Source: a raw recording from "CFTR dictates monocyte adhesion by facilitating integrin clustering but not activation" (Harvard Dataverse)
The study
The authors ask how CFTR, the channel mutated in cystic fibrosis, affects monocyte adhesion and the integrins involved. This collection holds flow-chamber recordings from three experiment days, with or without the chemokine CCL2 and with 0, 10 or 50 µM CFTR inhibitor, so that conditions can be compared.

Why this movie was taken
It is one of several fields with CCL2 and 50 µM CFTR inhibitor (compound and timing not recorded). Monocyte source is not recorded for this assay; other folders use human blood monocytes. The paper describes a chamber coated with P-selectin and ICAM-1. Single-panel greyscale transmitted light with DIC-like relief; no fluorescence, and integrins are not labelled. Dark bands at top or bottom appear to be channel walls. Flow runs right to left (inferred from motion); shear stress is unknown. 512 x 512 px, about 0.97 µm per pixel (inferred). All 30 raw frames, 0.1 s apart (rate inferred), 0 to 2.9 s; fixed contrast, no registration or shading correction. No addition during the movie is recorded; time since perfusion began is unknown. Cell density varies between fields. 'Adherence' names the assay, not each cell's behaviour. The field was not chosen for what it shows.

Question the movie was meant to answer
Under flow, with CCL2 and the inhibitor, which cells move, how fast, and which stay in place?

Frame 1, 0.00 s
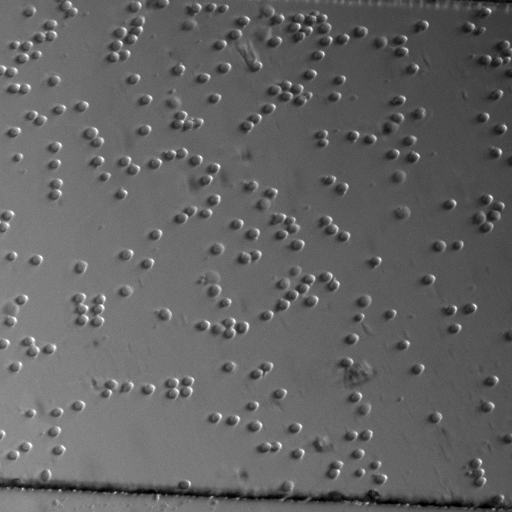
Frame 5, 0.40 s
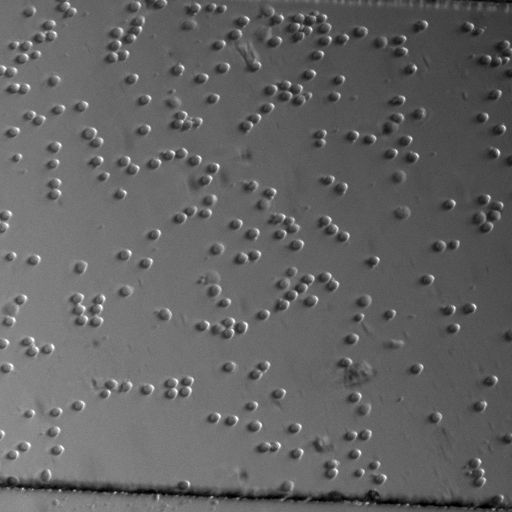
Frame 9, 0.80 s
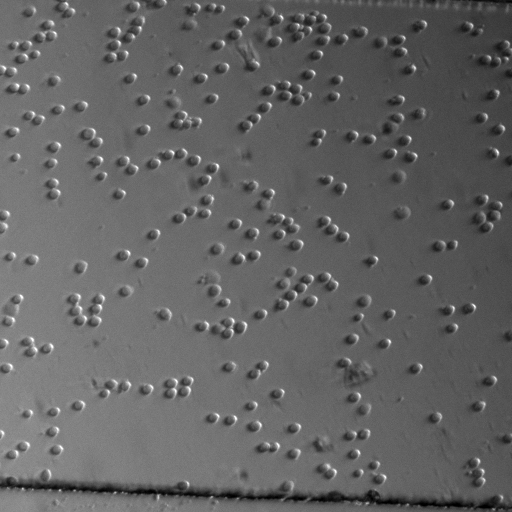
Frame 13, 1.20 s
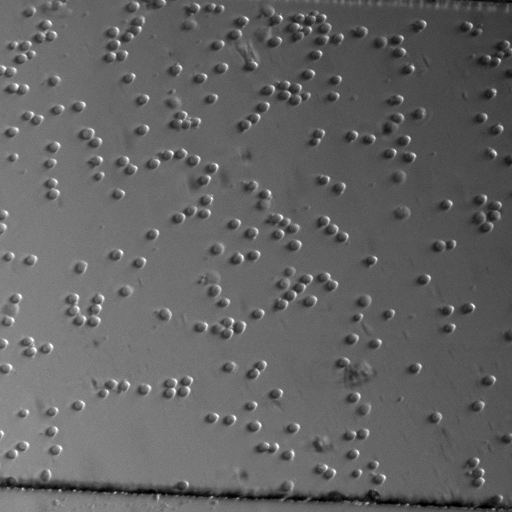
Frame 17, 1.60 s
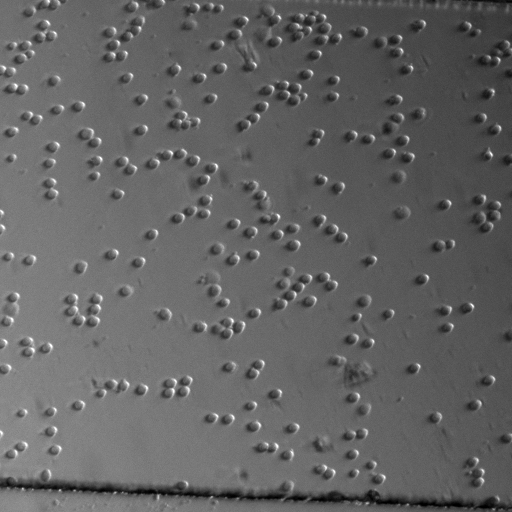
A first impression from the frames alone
Holding cells look like a separate population, and are mostly the pale ones. Frames and earlier tracking: about 20% of cells stay within 1 µm, almost none fall between 1 and 2 µm, and no early holder later leaves. More than half of the palest quarter hold, against about 7% of the rest. A gap rather than a tail suggests two states or two cell types instead of one range of rolling speeds. Inference: pale cells may be flatter and beginning to spread after integrin engagement, or dead, or platelets/lymphocytes/other contaminants. If they are non-viable or not monocytes, counting them as 'adherent' would bias the CFTR readout.

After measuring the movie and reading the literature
Cells that stay put are more often pale
In this flow chamber 36 of 215 tracked cells stayed in place while the rest rolled, and the palest quarter of cells stayed far more often (23 of 54) than the others (13 of 161), although why they are pale cannot be settled from the movie.

What cannot be tested comes first. These movies have no viability or lineage stain, no focus series and only 2.9 s of time, so why some held cells are pale stays open.

What is seen: 36 of 215 tracked cells stayed in place. The 26 strict holders also kept the same image, so they did not turn, while movers rolled a median of 5.5 µm. The zero spike far exceeds the rollers' slow tail (26 strict holders against 0.16 predicted), but the empty range above it is unremarkable (5 against 8.5). In this movie 0 of 30 early-still cells left. That does not generalise: in field 5 of the same condition 3 of 27 were still for a second and then moved off. 'Rolling' and 'stopped' are therefore real states during the movie, but not shown to be separate populations.

The palest quarter of cells held in 23 of 54 cases, against 13 of 161 for the rest, and the link recurs in both other CCL2+50 µM fields. It holds for bright rim, contrast range and overall relief, but not for the dark side. Only 15 of 36 holders are pale by a fixed cut-off, so 'mostly pale' is too strong. Fading movers to half contrast did not make them look still (1 of 179), so tracking did not produce the link. Averaging three frames could at most blur rollers slightly, which would make movers, not holders, paler. Defocus is a possible contributor because pale holders have soft edges.

My preferred cause, at about 50%, is that arrested cells of the same kind have flattened. Isolated pale holders (25 in three fields) have a lower peak optical path than movers and no detectable loss of integrated path, and are wider by an absolute threshold in 2 of 3 fields. These samples are too small to exclude a moderate loss, and in field 6 some holders appear simply larger. Dead or swollen cells remain possible.

Holding alone does not make cells pale: 180 of 216 held in CCL2+10 µM, with no pale link, and NA+0 showed none among 12 still cells. Dropping pale cells lowers the 50 µM still fractions from 17, 19 and 37% to 11, 12 and 28%, so counting them would slightly understate the difference from the 10 µM movie. These are too few movies to infer an inhibitor effect.

Arrest followed by spreading is known (PMC13685610; PMC6471475). What is left as new is a contrast-to-holding count in three fields of one condition; the source paper's text could not be checked.

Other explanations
1. Dead, dying or swollen cells stuck non-specifically, perhaps from 50 µM inhibitor or solvent (about 25%). For: pale cells are commoner in three 50 µM fields; a few faint smooth discs look like ghosts (146, 207). Against: no clear loss of integrated path, but swelling without leakage would pass this test. No viability stain.

2. Another or larger cell type (about 10%). For: holders in field 6 carry slightly more integrated path. Against: pale holders are not smaller than rollers, so platelets do not fit. No lineage stain.

3. Focal height as the main cause (about 12%). For: pale holders have much softer edges (0.23-0.25 vs 0.35). Against: in this movie movers blurred to the holders' edge softness (sigma 1 px) reach area 67, not 84 µm²; blur that matches area (sigma 2.5) drops rim to 32 and dark side to -31, against 60 and -48. In field 6 the needed area was smaller (73) but the dark side again failed. Gaussian blur only approximates DIC defocus, and no focus series exists.

4. Tracking locked to fixed background (<2%): excluded by half-contrast control (1 of 179), and pale cell 129 was tracked 11 µm.

5. One continuous process with long pauses rather than two fixed states (not excluded): 3 of 27 early-still cells in field 5 moved off within 3 s. The zero spike shows many cells stopped, not that they are a separate population.

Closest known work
Nearest: PMC13685610 (opened at search terms), the same group's follow-up. Same: rolling on P-selectin, chemokine-induced arrest on ICAM-1, then shape change and spreading. Differs: passages read do not link DIC paleness to holding; viability was tested after cytochalasin D.

PMC5434452 (opened): monocytes under flow counted as firmly adherent over 4 s or rolling. Differs: collagen, no shape link in passages read.

PMC6471475 (opened): neutrophils go from spherical to flattened within about 100 s. Differs: cell type, review.

PMC3656870 (opened): THP-1 arrest on VCAM-1 with CCL2, by atomic force. PMC3392659 (opened): review of arrest and spreading. PMC11760921: not openable.

Left as new: only the counted link between low bright-rim contrast and holding in three CCL2+50 µM fields.

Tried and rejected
Energy-map detection picked up wall and missed crowded cells. Frame-to-frame tracking drifted 1-2 µm for some still cells, so a start-to-end match decided holding. Blur did not reproduce all features. My earlier statement that most apparent leavers were pauses or slips was too generous: 3 of 27 in field 5 are real departures from a still first second. My earlier use of relative area as evidence of flattening was partly circular; the absolute threshold supports it in 2 of 3 fields. Dark-side contrast does not predict holding in any movie. Bias check: dropping pale cells changes the still fraction from 17 to 11%, 19 to 12% and 37 to 28% in CCL2+50 µM and leaves CCL2+10 µM at 83-84%. Ten searches of titles and abstracts found no report of the pale link.

